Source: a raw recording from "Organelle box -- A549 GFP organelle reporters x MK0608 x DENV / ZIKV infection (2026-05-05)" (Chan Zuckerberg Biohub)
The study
Live A549 human lung adenocarcinoma cells carry one GFP organelle marker and one mCherry virus reporter, with no infection or dengue or Zika virus, and with the viral replication inhibitor MK-0608 or its solvent DMSO. With this marker, uninfected DMSO (16 fields, well G2), uninfected MK-0608 30 uM (G3) and Zika with DMSO (10 fields, G4) were filmed.

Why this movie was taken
It is one field of the uninfected vehicle control, well G2; fields of a well may overlap and are not independent replicates. Top left: GFP-G3BP1, a stress-granule marker. Top right: label-free phase, one plane. Bottom left: mCherry pAL17, a ZIKV translocation sensor; from general knowledge, such sensors are anchored in the endoplasmic reticulum and move into the nucleus once cut by viral protease. Bottom right: merge, GFP green, mCherry magenta. Spinning-disk confocal, 0.353 µm per pixel; only 4 frames, at 0, 6, 12 and 18 h after the first, so cells can move, divide or detach unseen. GFP is a maximum projection that may not span the cells' depth. Gamma 0.7, fixed contrast, bright parts can saturate; bleaching, drift and focus are uncorrected.

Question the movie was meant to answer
Without virus or drug, how are G3BP1 and the sensor distributed, and do they or the cells change over 18 h?

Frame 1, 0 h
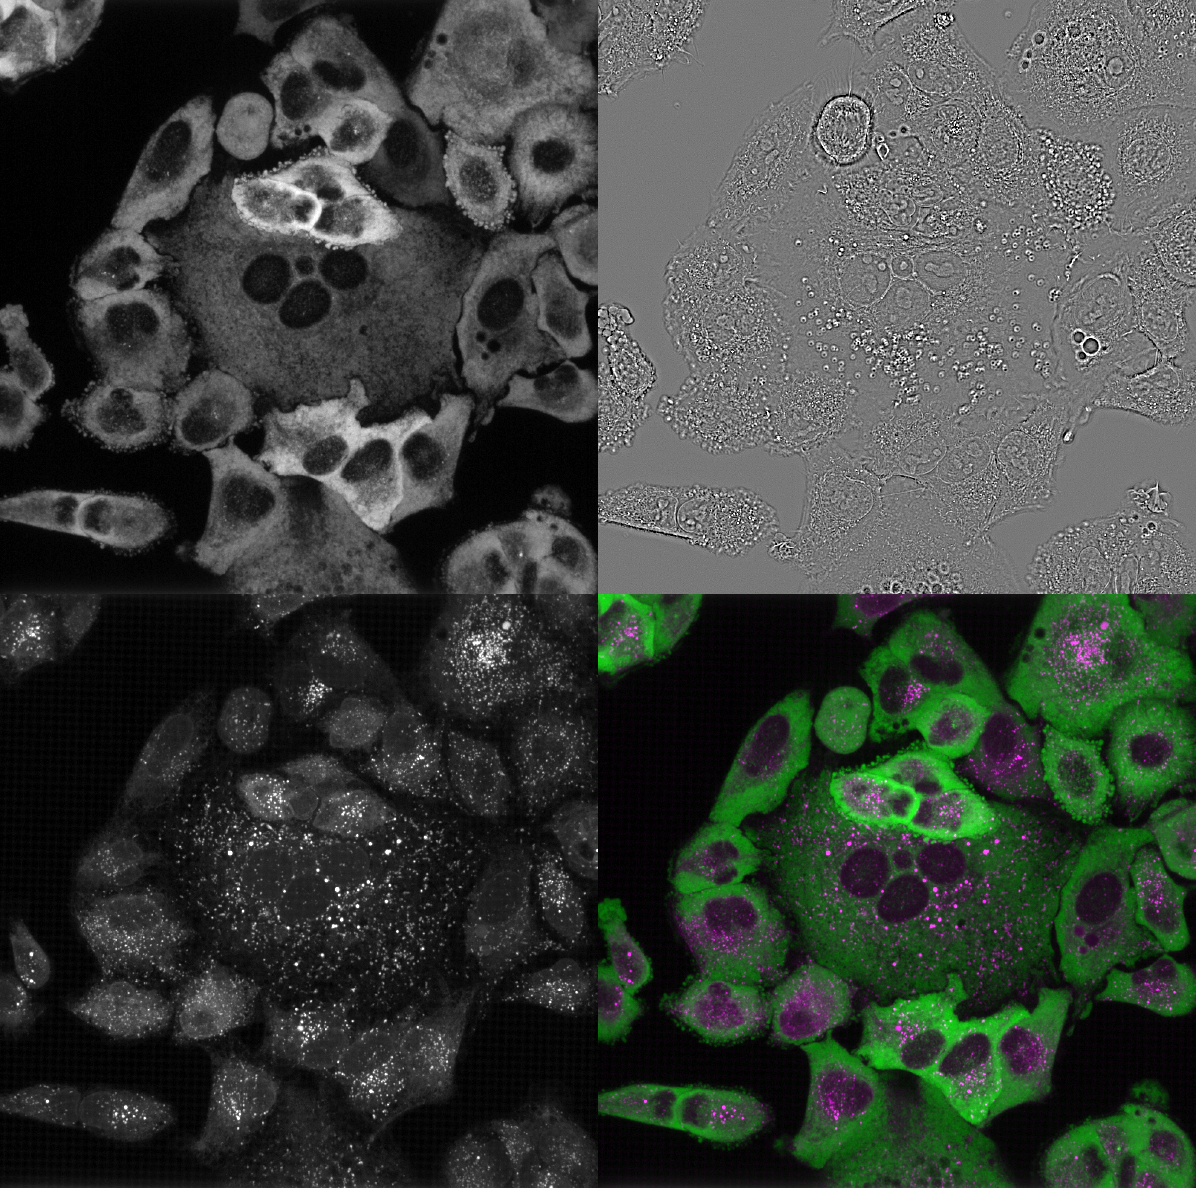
The A549 cells are at rest, with no sign of a stress response or of viral protease activity. G3BP1 is an RNA-binding protein that normally stays dissolved in the cytoplasm. When translation initiation stalls and untranslated mRNA is released, it condenses with that RNA into stress granules, a response flaviviruses are known to suppress. The mCherry sensor should stay outside the nucleus until viral protease cuts it. With neither virus nor drug, this field tests how stable both readouts are over 18 h.

G3BP1 fills the cytoplasm and is largely excluded from nuclei; the few faint specks are too sparse to call stress granules. Its brightness varies between cells, probably through both expression level and cell thickness. The sensor forms many cytoplasmic puncta over a weak diffuse signal, without strong nuclear filling. A smooth ER pattern is not obvious, so some puncta may be aggregates or mCherry persisting in lysosomes.

The population is uneven: a very flat giant cell holds three large nuclei and one small one, probably after failed division or fusion, while compact neighbours crowd around and partly over it, several with beaded, bleb-like margins. One rounded cell lacks a nuclear G3BP1 shadow, so it is probably in mitosis, with its nuclear envelope broken down.

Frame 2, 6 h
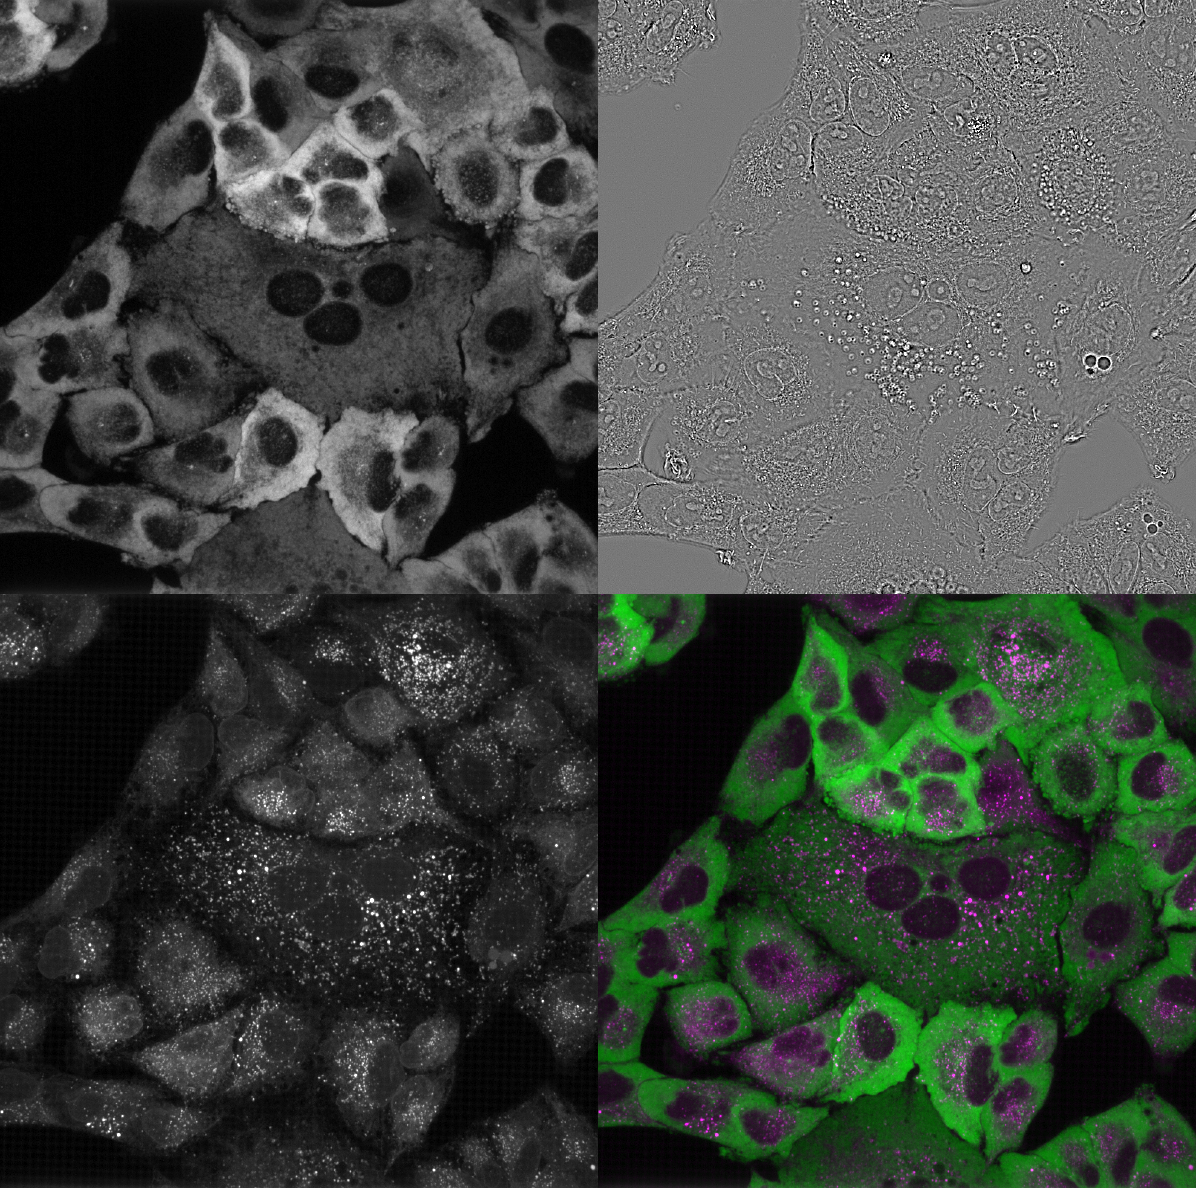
The population is still growing and spreading without a stress response. The rounded cell has gone, and two compact cells with similar G3BP1 levels, each with a nuclear shadow, now lie beside its former position. They are probably its daughters, which supports the mitosis reading, although the division itself fell between frames. Elsewhere, cells have spread or moved into former gaps, especially beside and below the giant cell, and several margins look smoother. The earlier beading was therefore probably at least partly reversible blebbing or incomplete spreading, not the start of death.

The giant cell keeps its three large nuclei and one small one in the same arrangement, so it has not visibly divided. Neighbours have pressed in or crept over its lower left margin, but it has stretched sideways and its visible area is about the same, so it is still adhering and spreading. Its refractile vesicles, perhaps lipid droplets or vacuoles, have left much of the outer cytoplasm and gathered nearer the nuclei, typically about 18 µm from the nearest nuclear centre instead of 24 µm. This suggests inward transport.

G3BP1 remains cytoplasmic and mostly diffuse, with only fine specks in a few cells. Sensor puncta stay largely outside nuclei, without clear nuclear filling. Both readouts thus tolerate division and movement, as expected without viral protease.

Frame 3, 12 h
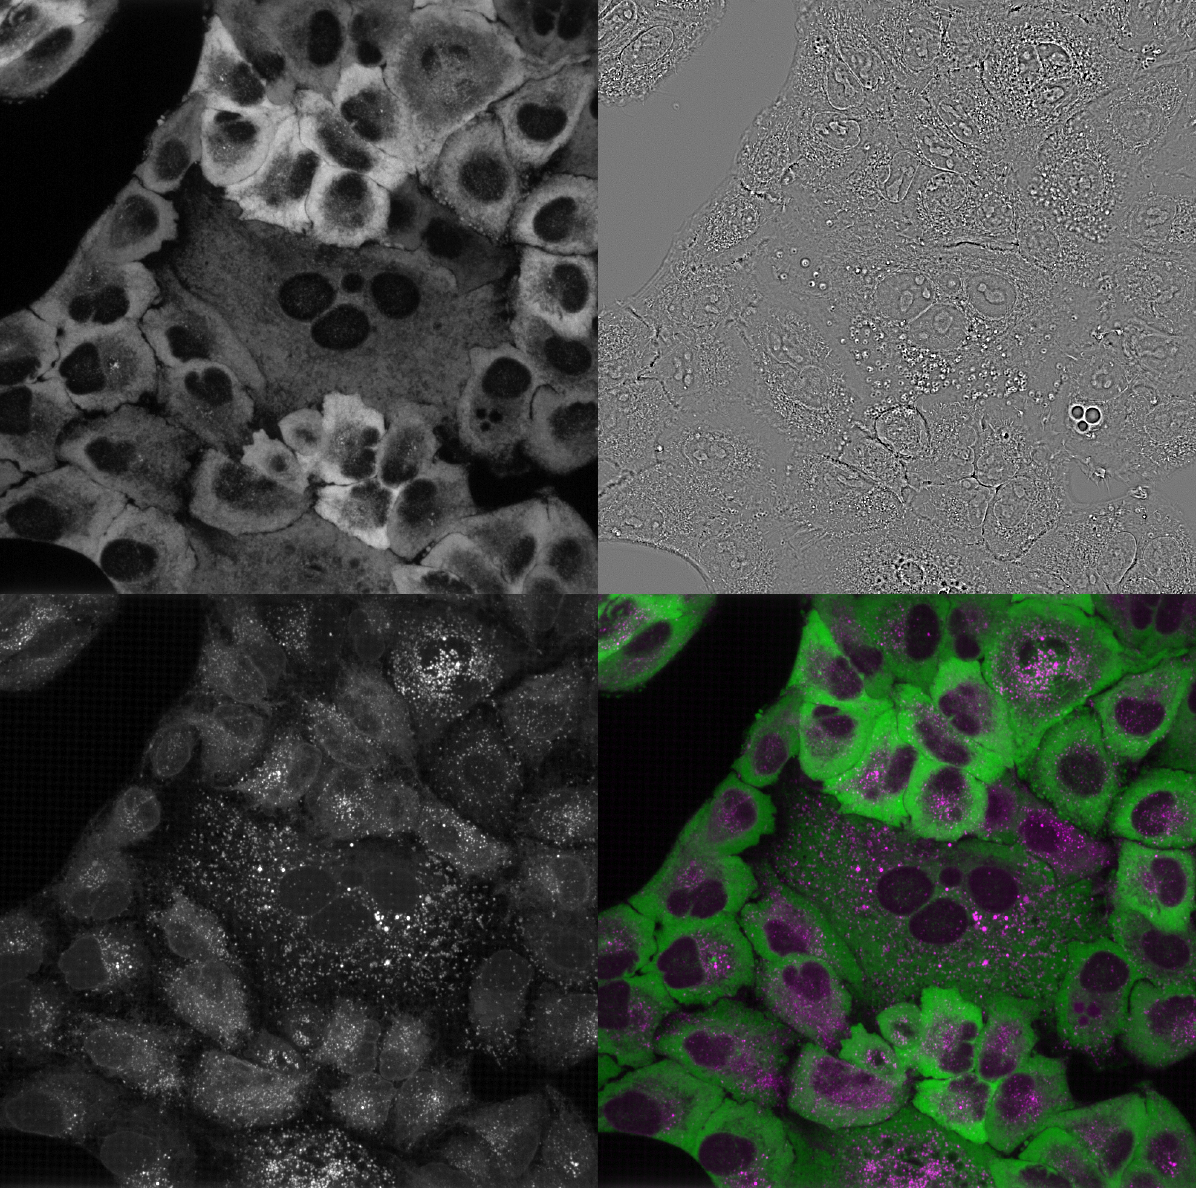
The population keeps dividing and closing its gaps, still without a stress response. The cell with little G3BP1 at the giant cell's upper edge has become two adjoining cells, both low in G3BP1 and carrying sensor; they are probably daughters inheriting its expression level. Beneath the giant cell, at least two more small cells have joined the cluster, through division or migration.

The giant cell again keeps all four nuclei, so it has probably left the cycle or is cycling slowly. Its visible area has fallen by about 15% as neighbours press on or overlap its edges. Its refractile vesicles stay gathered around and below the nuclei, no closer than at 6 h, although fewer remain far out to the sides. In the cell to its right, three G3BP1-free holes match refractile spheres, so they are probably vacuoles or droplets rather than micronuclei.

G3BP1 stays diffuse apart from one cell's small juxtanuclear cluster, too isolated to call stress. The sensor faintly outlines several nuclei, fitting partial ER and nuclear-envelope anchoring, without the strong nuclear filling expected after cleavage. Its puncta have dimmed, with about half as many bright ones per cell area as at 0 h while the diffuse signal holds, so the mCherry in them is probably bleaching or being cleared.

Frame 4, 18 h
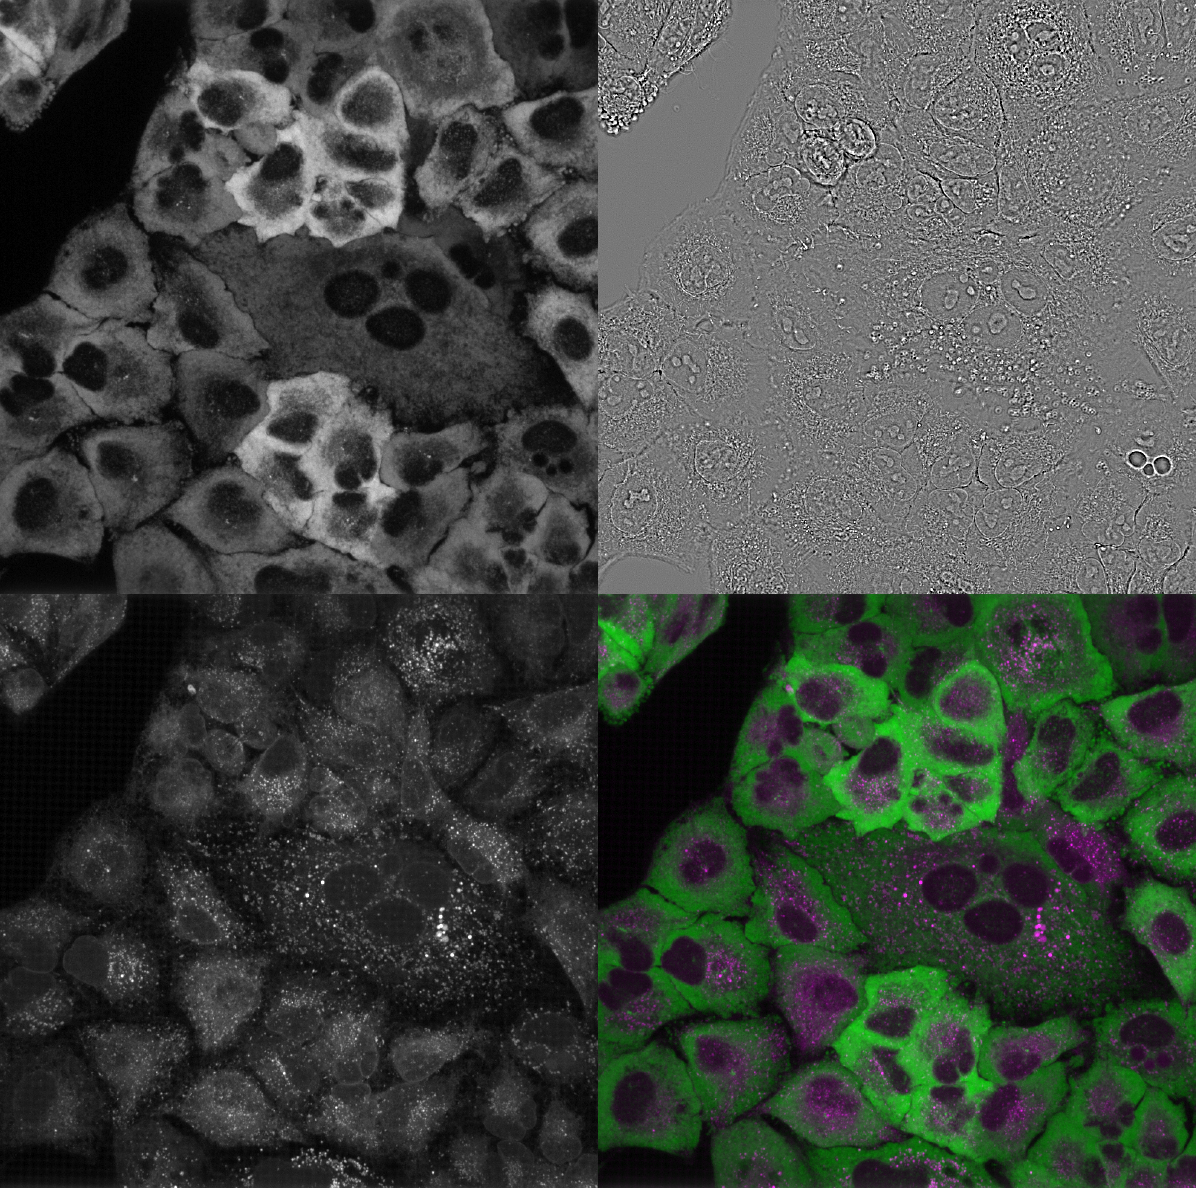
The population ends the 18 h still growing and rearranging, with neither readout switching on. To the right of the upper G3BP1-rich cluster, one large cell has been replaced by two similar ones, probably daughters. Two touching, phase-bright round cells a little inside the left free edge are probably finishing division: both have the dim, nearly even G3BP1 of the rounded cell at 0 h, and sensor signal converges where they meet, as it could at a midbody. Detaching cells would look similar in phase. The upper part of that edge has advanced outward by a few micrometres, while the giant cell's nuclei have moved about 15 µm the opposite way, so crowded cells are probably pushing and crawling, beyond any stage drift.

The giant cell keeps its four nuclei, and its largest sensor puncta stay beside them, which fits long-lived aggregates or lysosomal mCherry. Its refractile vesicles remain gathered close to and below the nuclei, so the inward gathering has lasted since 6 h. The neighbour's three spheres have travelled with it, supporting vacuoles or droplets.

G3BP1 stays diffuse with scattered specks, and the 12 h juxtanuclear cluster has faded. The sensor still does not fill nuclei, as expected without viral protease, and its puncta are dimmer again, with about a third as many bright ones per cell area as at 0 h.

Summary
G3BP1 is an RNA-binding protein that condenses into stress granules when translation stalls. The sensor should stay outside the nucleus until viral protease cuts it. Without virus, G3BP1 stays mostly diffuse in the cytoplasm and the sensor stays mainly in cytoplasmic puncta, while the A549 cells divide, spread and crowd. At 0 h one rounded cell, probably mitotic, lacks a nuclear G3BP1 shadow and several compact cells have beaded margins. By 6 h two probable daughters lie beside the rounded cell's former position, most margins are smoother, and a giant cell's refractile vesicles have gathered nearer its nuclei, where they stay. By 12 h neighbours have closed many gaps, and a cell low in G3BP1 has apparently become two. At 18 h the left sheet edge has advanced a little further, and a pair of round cells is probably finishing division. The giant cell keeps three large nuclei and one small one in every frame, being pushed or crawling without visibly dividing. No division was caught directly.

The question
Largely answered for this field. In all four frames G3BP1 is mostly cytoplasmic and excluded from nuclei, with scattered specks and small isolated clusters, the clearest one juxtanuclear at 12 h and faded by 18 h; no population-wide granule response appears. The sensor is punctate with a weak diffuse component, faintly outlines some nuclei, and never strongly fills them: its typical nuclear level stays near 0.8 of the surrounding cytoplasm throughout. In one Zika-infected field measured the same way, that ratio climbs from 0.8 to 2.6 and bright G3BP1 foci multiply, so both absences here are meaningful. The one steady reporter change is dimming of the sensor puncta, with bright ones per cell area falling to about a third. The cells spread from about three quarters to nine tenths of the field and become more crowded. A brief stress response between frames would be missed, faint nuclear sensor is hard to separate from signal above or below the nucleus, and one field cannot represent the well.

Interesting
1. The giant cell keeps four nuclei for 18 h while neighbours multiply. It may be a non-cycling polyploid cell from failed division or fusion. It is not unique: a second large cell, at the upper right, shows three nuclei in phase at 12 and 18 h. The persistence is clear; arrest is a guess. EdU labelling, DNA content and p21 staining would test it, with longer, faster filming.

2. Sensor puncta dim across the whole field while their total density and the diffuse signal hold. In the giant cell the brightest ones become fewer, and several line up beside the nuclei by 18 h. The same loss occurs in another field of this well and in one field with MK-0608, so it is neither peculiar to the giant cell nor a drug effect. Bleaching of slowly renewed mCherry, clearance, or dilution by growth could each explain it. The dimming is clear, its cause is not, because puncta cannot be tracked over 6 h. Varying the exposure would test bleaching; LAMP1 and ER markers, with imaging every minute, would show what the puncta are.

3. Several cells have lobed nuclear shadows or several separate G3BP1-free holes. Some lobes are outlined by the sensor and contain phase-visible nucleoli, so they are probably lobed nuclei, perhaps with micronuclei; others match refractile spheres and are probably vacuoles or droplets. The shapes are clear, the identities only partly. DNA and lamin staining would separate them and show whether they distort nuclear sensor measurements.

